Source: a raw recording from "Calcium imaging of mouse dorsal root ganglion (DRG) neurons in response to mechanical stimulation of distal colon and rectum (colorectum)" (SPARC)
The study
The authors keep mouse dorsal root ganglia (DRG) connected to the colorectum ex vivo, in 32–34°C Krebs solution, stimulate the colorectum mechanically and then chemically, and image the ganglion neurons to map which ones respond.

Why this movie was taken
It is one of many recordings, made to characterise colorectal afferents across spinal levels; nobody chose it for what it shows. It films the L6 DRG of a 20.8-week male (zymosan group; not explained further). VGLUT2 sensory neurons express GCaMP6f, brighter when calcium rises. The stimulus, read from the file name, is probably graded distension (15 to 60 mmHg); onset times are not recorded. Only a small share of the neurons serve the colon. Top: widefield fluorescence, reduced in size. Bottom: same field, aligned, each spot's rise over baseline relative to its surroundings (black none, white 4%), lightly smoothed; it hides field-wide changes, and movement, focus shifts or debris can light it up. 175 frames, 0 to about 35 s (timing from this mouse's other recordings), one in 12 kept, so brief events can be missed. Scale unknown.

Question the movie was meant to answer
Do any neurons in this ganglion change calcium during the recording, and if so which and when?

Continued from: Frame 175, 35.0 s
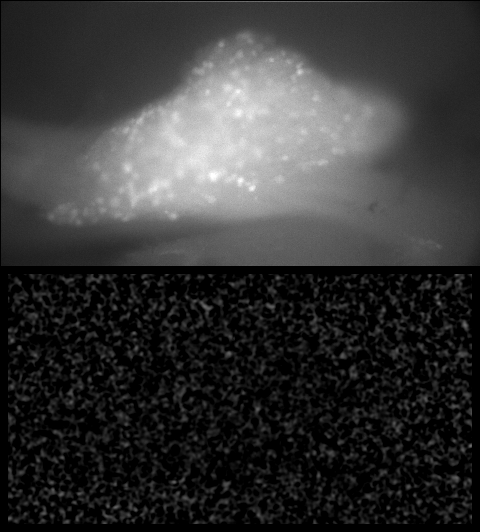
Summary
The L6 ganglion houses sensory neurons whose peripheral endings detect stimuli in their target tissues. Spikes reaching the soma open voltage-gated calcium channels, so GCaMP6f brightens; pumps and exchangers then clear the calcium. Most neurons stayed quiet. One, beside the upper-middle pair, raised calcium to about 3% within half a second at 5.0, 11.5, 17.9 and 24.4 s, held it for about 5 s each time, and decayed to about 1 to 1.5% in between. It rose again from about 32.5 s to the end. On the upper flank, toward the blunt end, a soft, probably deeper neuron rose from 5.2 s, peaked near 6.4 s and had almost gone by 7.8 s. Its sharper neighbour burst at 0.4 to 1 s and 1.6 to 2.2 s, then rose from about 6 s, stayed high until 8.9 s and was nearly lost by 11.3 s.

The ganglion itself was displaced slightly from 11.4 to 16.2 s, more from 17.8 to 22.6 s, and most from 24.2 to 29.3 s, with rim somata brightening while central cells blurred. It then relaxed slowly.

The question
Yes. Three neurons very probably changed calcium. The soma beside the upper-middle pair responded four times in step with the displacements and with a presumed first step at about 5 s, when the tissue hardly moved. It rose while its neighbours dimmed, decayed over about a second while they recovered, and reached the same height whatever the displacement, so movement cannot explain it. Among some 140 somata checked it was the only one to do this. The 5.4, 11.9, 16.5, 17.5 and 33.4 s frames show parts of it; in the later holds, blurring partly hides it. The two upper-flank neurons are clear at 1.8, 6.4, 7.8 and 8.4 s. The blunt-end soma follows tissue movement and cannot be counted. Movement could hide weak responses after 17.9 s.

Stimulus times are not recorded, but this mouse's other distension recording of the same ganglion shows the same displacements at nearly the same times, while a shear recording shows a single long one. Distension steps are therefore the likely cause, and published steps in such a preparation last 5 s (PMC6513768).

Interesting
1. One neuron answered every presumed step with a similar, sustained plateau. In published work low-threshold muscular and muscular-mucosal afferents respond from 15 to 60 mmHg (PMC6513768), and it would fit either class. I am confident of the step-locking and fairly confident of the class. Its late rise, without displacement, is unexplained. Synchronised pressure and faster sampling of single spikes would test both.

2. The sharp upper-flank neuron fired before any displacement and ignored the last three steps. A soma at the same place is also active before the stimulus in this mouse's shear recording, so spontaneous or ongoing firing is likelier than a distension response. Sensitisation after zymosan is a guess. Coupling to its soft neighbour is possible, since colonic inflammation increases neuron-neuron coupling in DRG (PMC4602093), but it burst alone earlier, so my confidence is low. A long unstimulated baseline and gap-junction block would test this.

3. The soft neuron responded clearly only at the first step here, yet a soma at nearly the same place rises with the steps in the other distension recording. Rapid adaptation, or depth and blur, could explain the difference. Imaging at several depths with a movement-insensitive reference fluorophore would separate these.

